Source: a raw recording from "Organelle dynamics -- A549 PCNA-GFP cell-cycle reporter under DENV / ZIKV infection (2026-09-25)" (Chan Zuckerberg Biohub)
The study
Live A549 human lung adenocarcinoma cells, endogenously tagged with PCNA-GFP (a cell-cycle reporter that marks S-phase DNA replication foci), were left uninfected or infected with dengue or Zika virus at MOI 5 (70,000 cells seeded per well). They were imaged in 3D on the mantis label-free and light-sheet microscope.

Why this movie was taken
It is one of 33 fields of the Zika condition (well C4), in a collection for comparing organelle and cell-cycle dynamics with and without infection; it was not chosen for what it shows. Left panel: PCNA-GFP fluorescence (white), a projection that may not span the full cell depth, reduced in size, gamma 0.55, fixed contrast; the brightest parts can saturate. Right panel: label-free phase of the same field, one plane. There are 91 frames, 30 min apart, from 3 h to 48 h after infection, so virus was added before the first frame. Scale 0.227 µm per pixel of the original file. No channel reports which cells are infected. Bleaching, drift and focus are uncorrected. Fields of one well may overlap and are not independent replicates.

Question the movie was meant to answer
How do PCNA-GFP signal, cell cycle and cell appearance behave over time in a culture exposed to Zika virus, and do they differ from uninfected or dengue-infected cultures?

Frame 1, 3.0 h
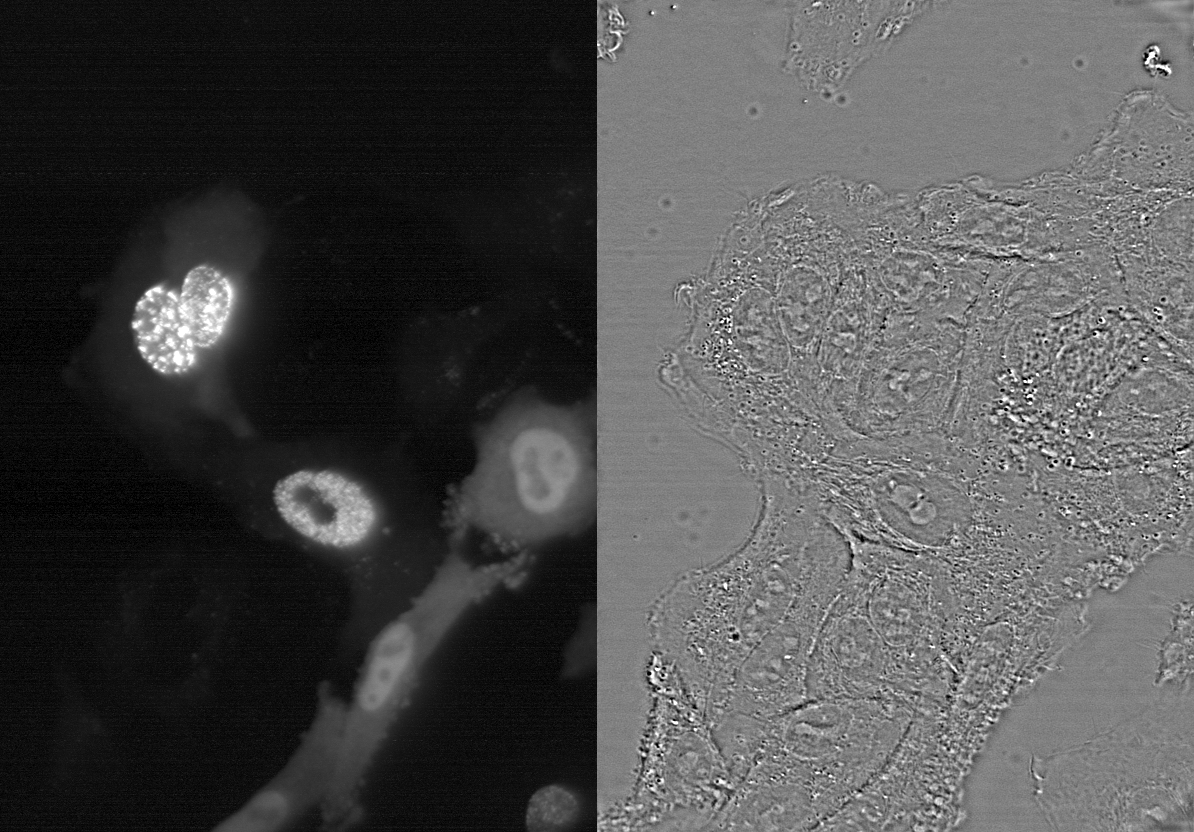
These A549 epithelial cells form a spread, adherent island, and in some of them PCNA-GFP shows where DNA is being copied. PCNA is the ring-shaped clamp that holds DNA polymerases on their template. Outside S phase it is mostly diffuse in the nucleoplasm, while during S phase it gathers at replication sites: many fine foci over euchromatin early, then foci at the nuclear and nucleolar edges, then fewer, larger foci over late-replicating heterochromatin.

At 3 h the reporter cells are out of step. Two touching nuclei are in mid to late S phase, one with coarse clumps and the other with finer foci and a bright rim; they may be sisters, or share one binucleate cell. Below them, a finely granular nucleus with a dark nucleolar void is probably in early S. Two cells farther along have smooth nuclear PCNA plus cytoplasmic signal, so they are in G1 or G2. Most cells seen in phase have little detectable GFP, so the reporter follows only a minority.

Zika replicates its RNA on remodelled ER membranes, and at 3 h is usually still entering and beginning translation. The cells are flat, with clear nucleoli; granules crowding some cytoplasms cannot be attributed to virus. The test is whether replication, division and survival change.

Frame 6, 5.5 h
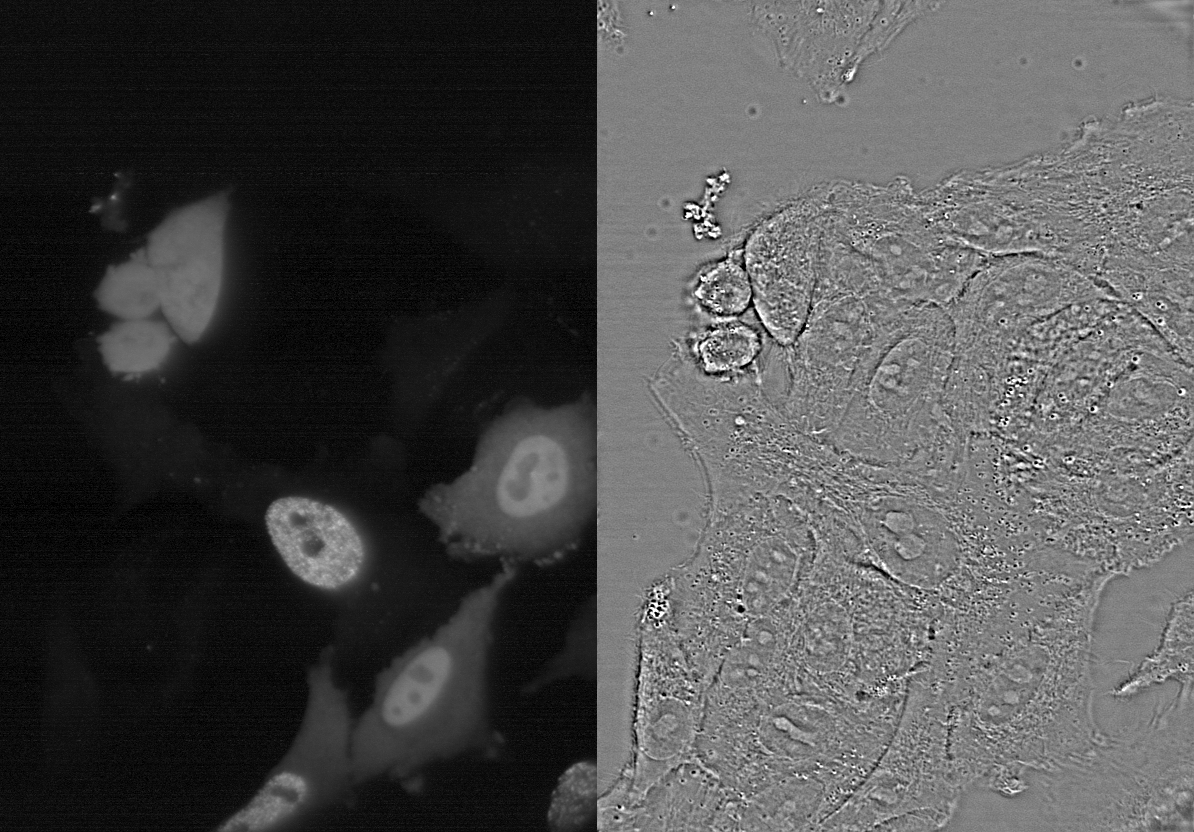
The paired nuclei finish copying their DNA and go on into mitosis, one slightly ahead of the other. The leading nucleus loses nearly all its PCNA foci by 3.5 h; the other drops to a few late-replication foci, mostly at the rim, at 4 h and is smooth by 4.5 h, as clamps are unloaded from completed DNA. Both still hold PCNA at 5 h, but by 5.5 h it fills three bodies, two small and rounded and one larger and tapered. The simplest reading is that they are two neighbouring cells: the leader has already split into two newborn daughters, while the other has just lost its nuclear envelope and is drawing in its edges. Chromosomes are not resolved at this moment, so a three-way division of one binucleate cell cannot be formally excluded. Either way G2 was short, at most about 2 h.

The central granular nucleus stays in S phase. A cell at the lower edge, smooth at 3 h, has gained foci since about 4 h, so it has entered S phase from G1. With replication both starting and finishing, there is no sign yet of a viral block.

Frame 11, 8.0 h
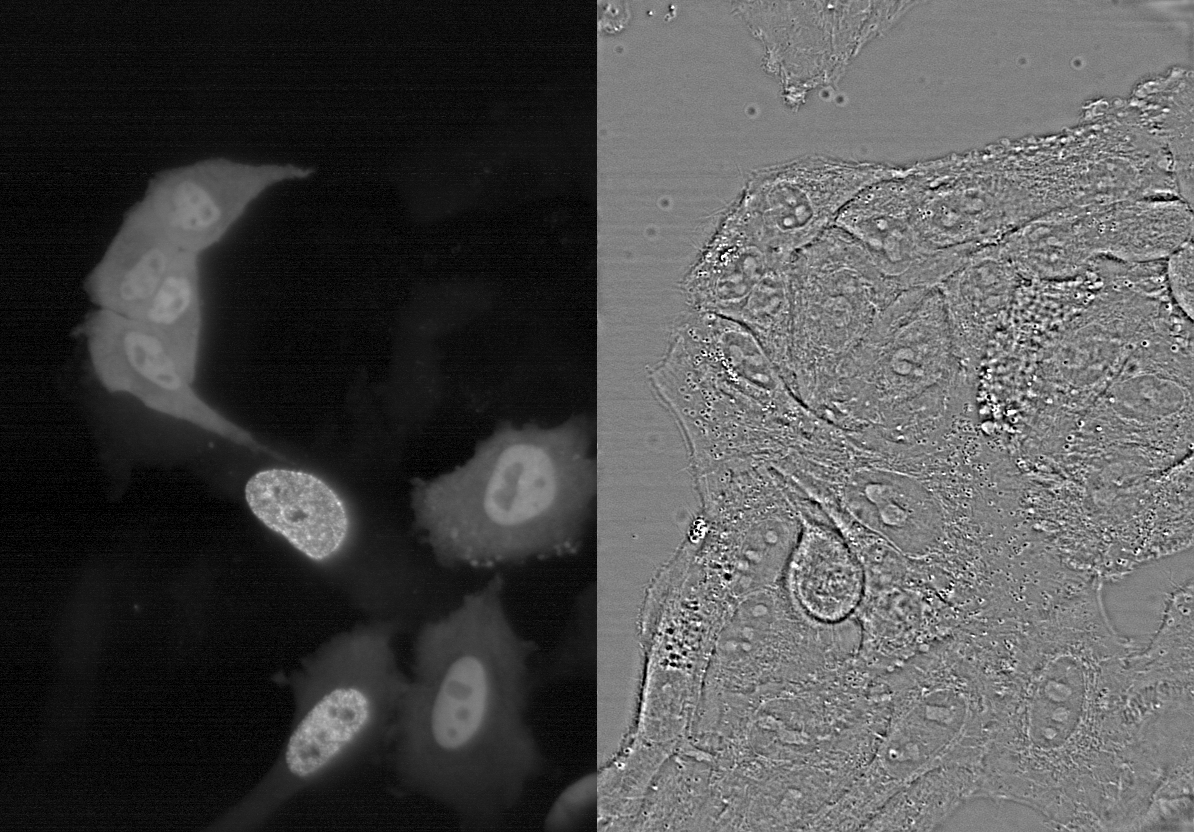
Both paired cells complete mitosis, giving two sister pairs that are rebuilding nuclei for G1. The two small cells seen at 5.5 h are one pair, already importing PCNA by 6 h. Their larger neighbour rounds up at 6 h and shows two parallel bands that exclude PCNA, probably its chromosomes separating in anaphase; by 6.5 h it has divided into an end cell and an inner cell. The inner one comes to lie against a first-born daughter, so the two touching nuclei here are cousins or neighbours, not sisters. The reformed envelopes import PCNA again, so nuclei and nucleolar voids sharpen by 8 h as the cells flatten, and the end cell extends a long process.

The central nucleus stays in S phase, but its foci are coarser and gather at the nuclear rim by 8 h, which suggests a move from early to mid S. The lower cell keeps replicating, and two others stay smooth.

Dimmer neighbours round up too; one gives two small round cells at 7.5 h, probably daughters, though their granular remnant at 8 h leaves death possible. Overall, replication and division continue, without evident arrest, at a time when Zika RNA synthesis is typically just building up.

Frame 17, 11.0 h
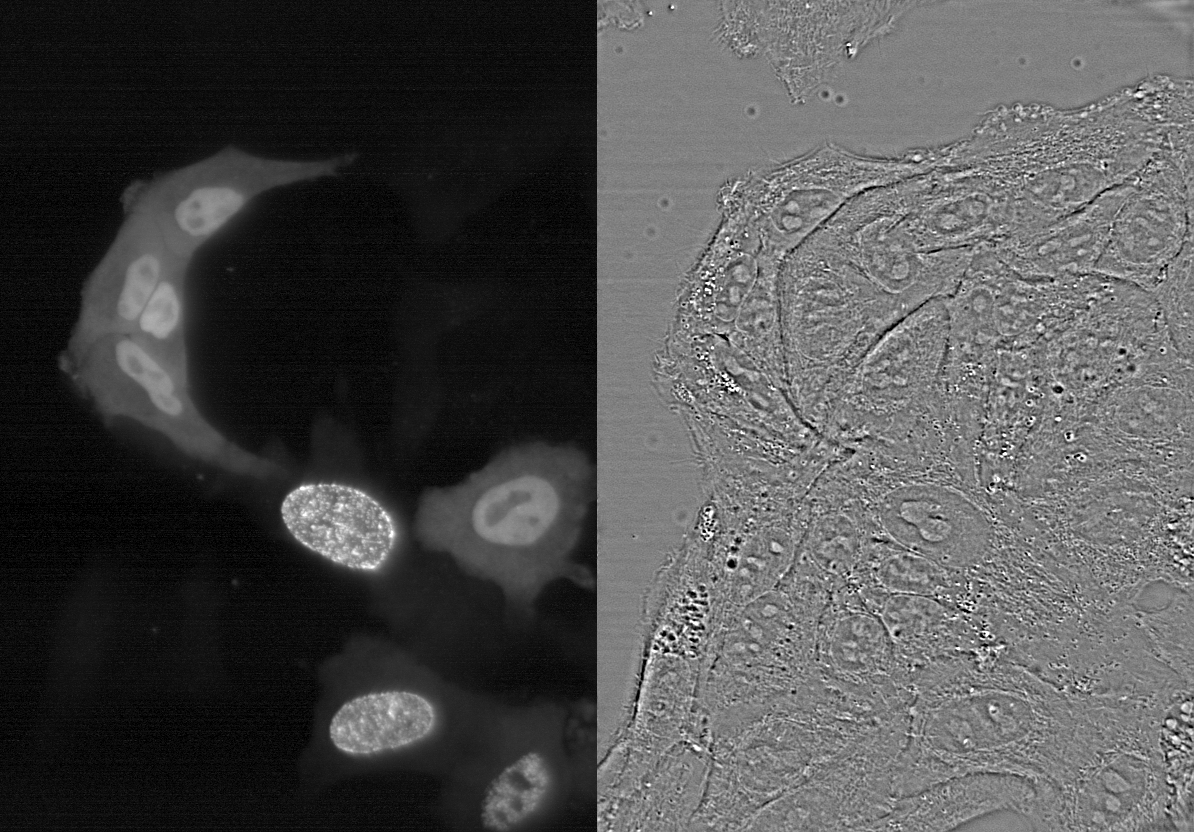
Another cell crosses from G1 into S phase, so origins are still firing 11 h after virus exposure. The smooth lower neighbour stays diffuse through 9.5 h, then shows bright PCNA foci around dark nucleolar voids at 10 h. That switch within half an hour resolves its earlier G1-or-G2 ambiguity in favour of G1. Clamp loading onto newly fired origins probably gathers PCNA already in the nucleus, without needing new synthesis.

The two replicating nuclei progress more slowly. The central one enlarges, its nucleolar void fades and its foci become brighter and more separate, with a beaded rim, consistent with mid S; it has replicated for at least 8 h. The other gains a sharper rim and a transient bright internal patch. The four daughters show stronger nuclear PCNA but no foci, as expected of G1 cells rebuilding their nuclei.

A rounded, dim neighbour splits into two parts at 8.5 h and flattens by 9 h, so it probably divided. No Zika-attributable block or death is evident.

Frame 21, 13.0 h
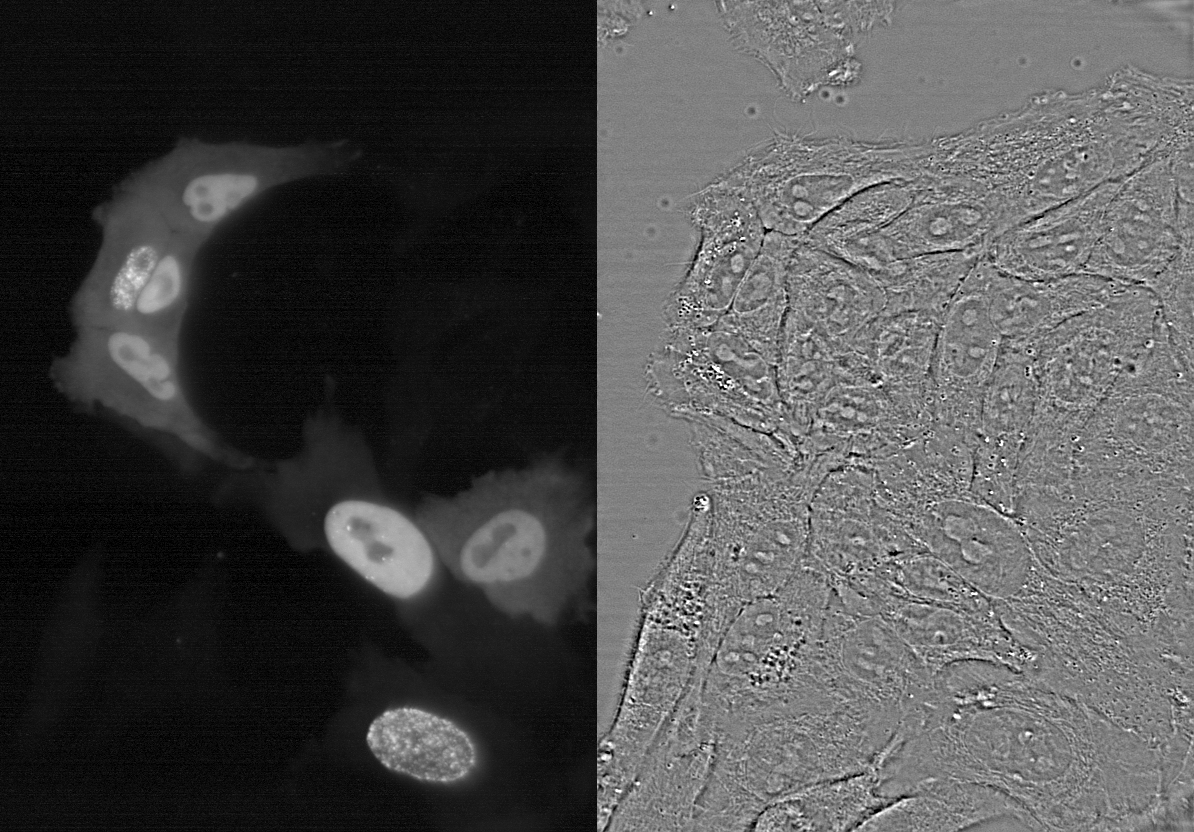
The central cell finishes copying its genome and enters G2, about 10 h after it was first seen replicating. Its PCNA gathers into larger, separate foci by 12 h, thins by 12.5 h to bright spots at the nuclear rim and around the nucleoli, and is almost all diffuse at 13 h. The last heterochromatin is probably done and the clamps unloaded, so the nucleoplasm fills evenly and the nucleolar voids reappear.

One of the two first-born daughters gains foci by 12.5 h, while its own sister and the later-born pair, including the cell that touches it, stay smooth. Born between 5 and 5.5 h, it spent roughly 7 h in G1. The lower cell is still replicating after about 9 h. The smooth right-hand cell has stayed unchanged for 10 h, which favours a long G1 or quiescence over G2.

Among the GFP-dim cells, two neighbours retract at 11.5 h, and four smaller cells are present by 12 h and have respread by 13 h, probably from two divisions. Replication and division still continue under Zika exposure.

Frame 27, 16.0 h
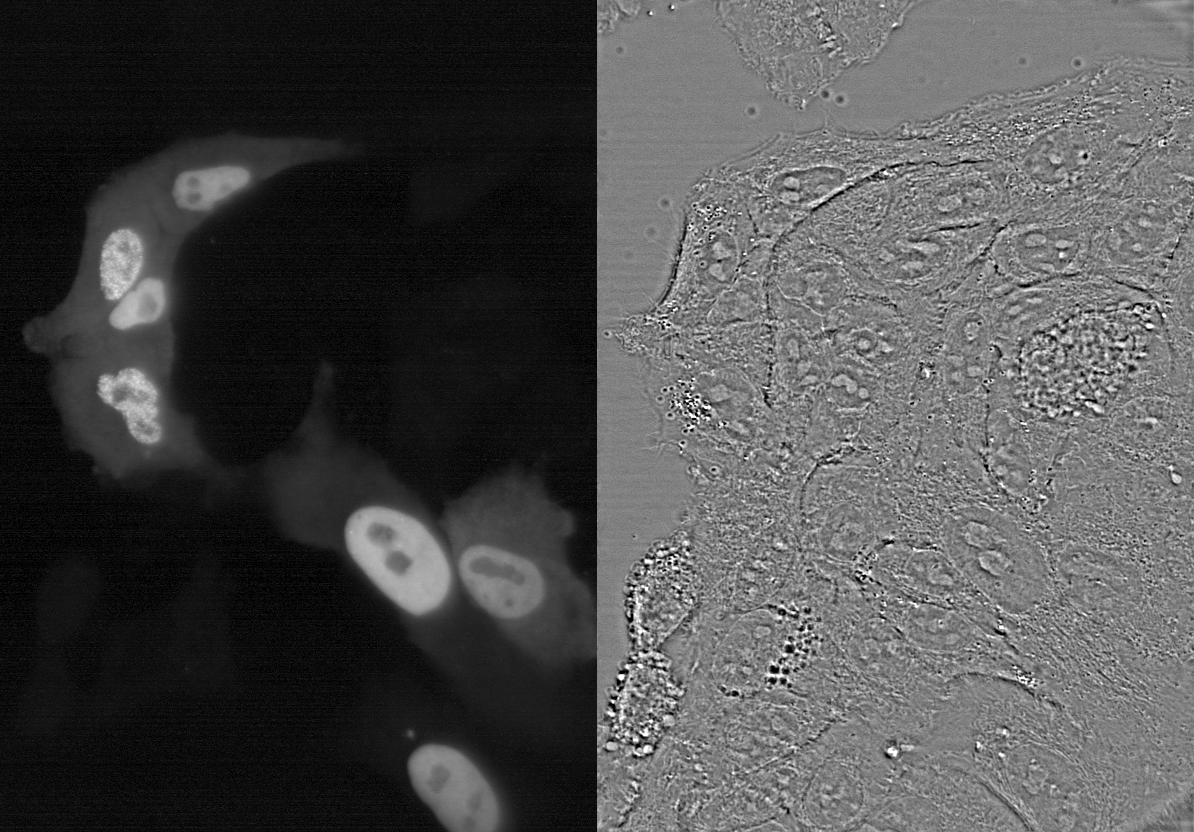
The lower cell finishes copying its genome and enters G2, about 11 h after its first foci. Its PCNA gathers into fewer, larger late-replication foci by 14.5 h, is mostly diffuse with a few rim spots at 15 h, and is smooth by 15.5 h, consistent with clamps unloading from completed DNA. The central cell loses its last spots but has not divided after about 3 h in G2. That is longer than the paired cells took, though not yet clear arrest.

The lobed nucleus, which belongs to the sister of the daughter already replicating, fires origins at 14 h, after a G1 of about 8.5 h. Both first-born sisters have thus entered S phase within 1.5 h of each other, while both members of the later-born pair remain smooth. Sisters often inherit similar readiness to divide from their mother, so this split may predate birth.

Among the GFP-dim cells, the elongated edge cell rounds up and splits in two by 15 h, probably by mitosis, but its daughters stay granular and poorly spread at 16 h. Another cell rounds at 14 h, looks two-lobed at 14.5 h, then becomes a persistent coarse, vesiculated mass. That could be slow post-mitotic spreading, failed division or death; without an infection marker, Zika cannot be blamed.

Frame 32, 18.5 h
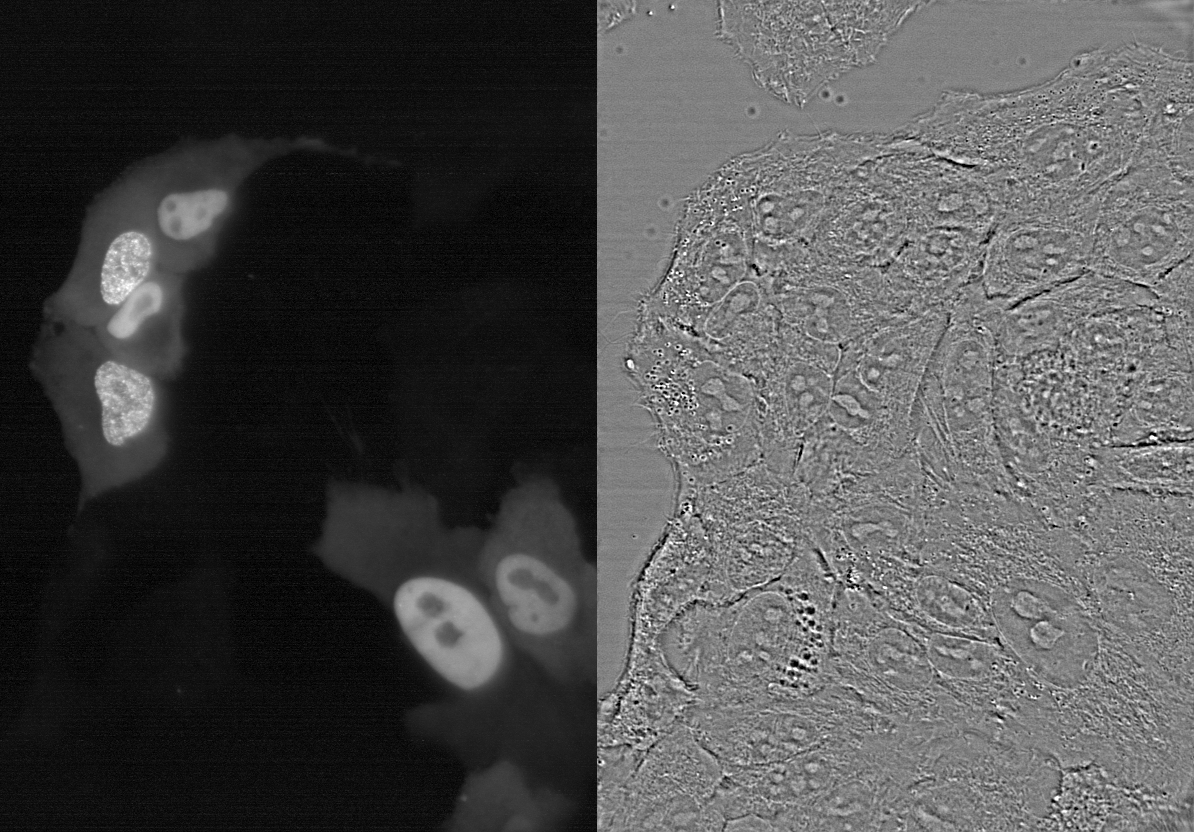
The lower reporter cell ends a short G2 and enters mitosis. Its smooth nucleus loses its boundary between 16.5 and 17 h, so PCNA spreads through a retracting cell body, and it rounds by 17.5 h, roughly 1.5 h after replication ended. A spreading reporter cell is back at the field's edge by 18.5 h, but two daughters are not confirmed. The central cell stays intact and smooth after 5.5 h in G2, making a delayed or arrested G2 more plausible, though DNA damage, infection or chance could explain it.

The first-born sisters keep replicating; the later-born pair remain without foci about 12 h after division. In one of those two, the nucleus narrows and begins to curve around a rounded PCNA-poor zone that becomes visible in its cytoplasm between 17 and 18 h. Zika replication vesicles cluster on one side of the nucleus in most infected A549 cells by 24 h [PMC13288479], so this could be an early viral compartment, but a vacuole or crowded organelles would also exclude PCNA.

Among GFP-dim cells, the edge daughters flatten and the vesiculated mass spreads out, which argues against death and for slow recovery. Two further cells round at 17 to 17.5 h and respread, probably after mitosis. There is no culture-wide block.

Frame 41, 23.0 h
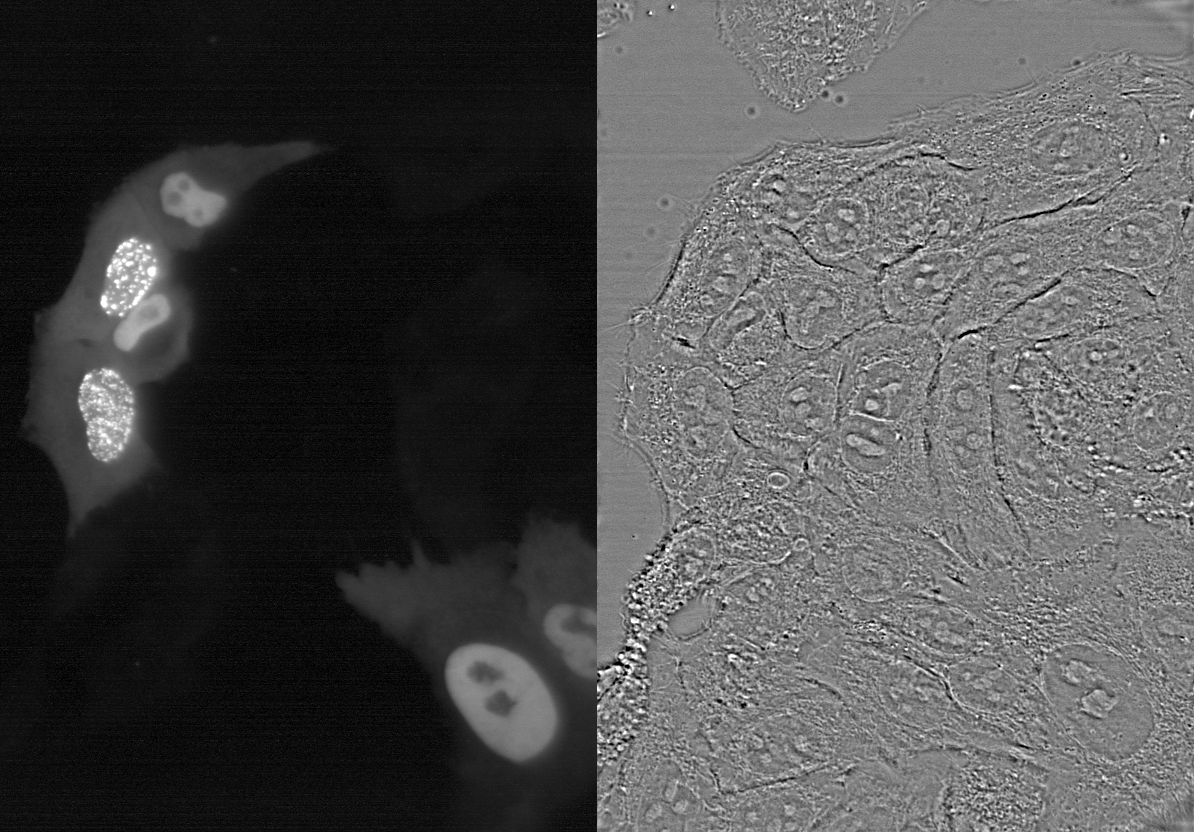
The first-born sisters move deeper into S phase, while the later-born pair still hold back. The upper replicating daughter, about 10.5 h after its first foci, has resolved its fine PCNA pattern into larger, separate bright foci, many at the nuclear rim by 23 h. That suggests a shift toward mid to late-replicating heterochromatin. The lobed one follows with denser foci, in keeping with its later start. The other two remain smooth about 16.5 h after division, so prolonged G1 or quiescence is increasingly plausible.

In one of these two the PCNA-poor body grows to about the size of its nucleus by 21 to 23 h; phase shows a finely granular, rounded cytoplasmic region there rather than a clear vacuole, and the nucleus bends around it. An enlarging organelle cluster, viral or otherwise, fits better than an empty vacuole.

The central cell stays smooth and intact after 10 h in G2, which strengthens the case for arrest, with cause unknown. It still migrates, its trailing margin drawn into spiky retraction fibres.

Division continues among GFP-dim cells: one rounds at 21 h, is two cells at 21.5 h and has flattened by 22 h. The granule-bearing cell retracts at 22 h into two clumps with two faint PCNA bodies and has respread by 23 h, probably after mitosis.

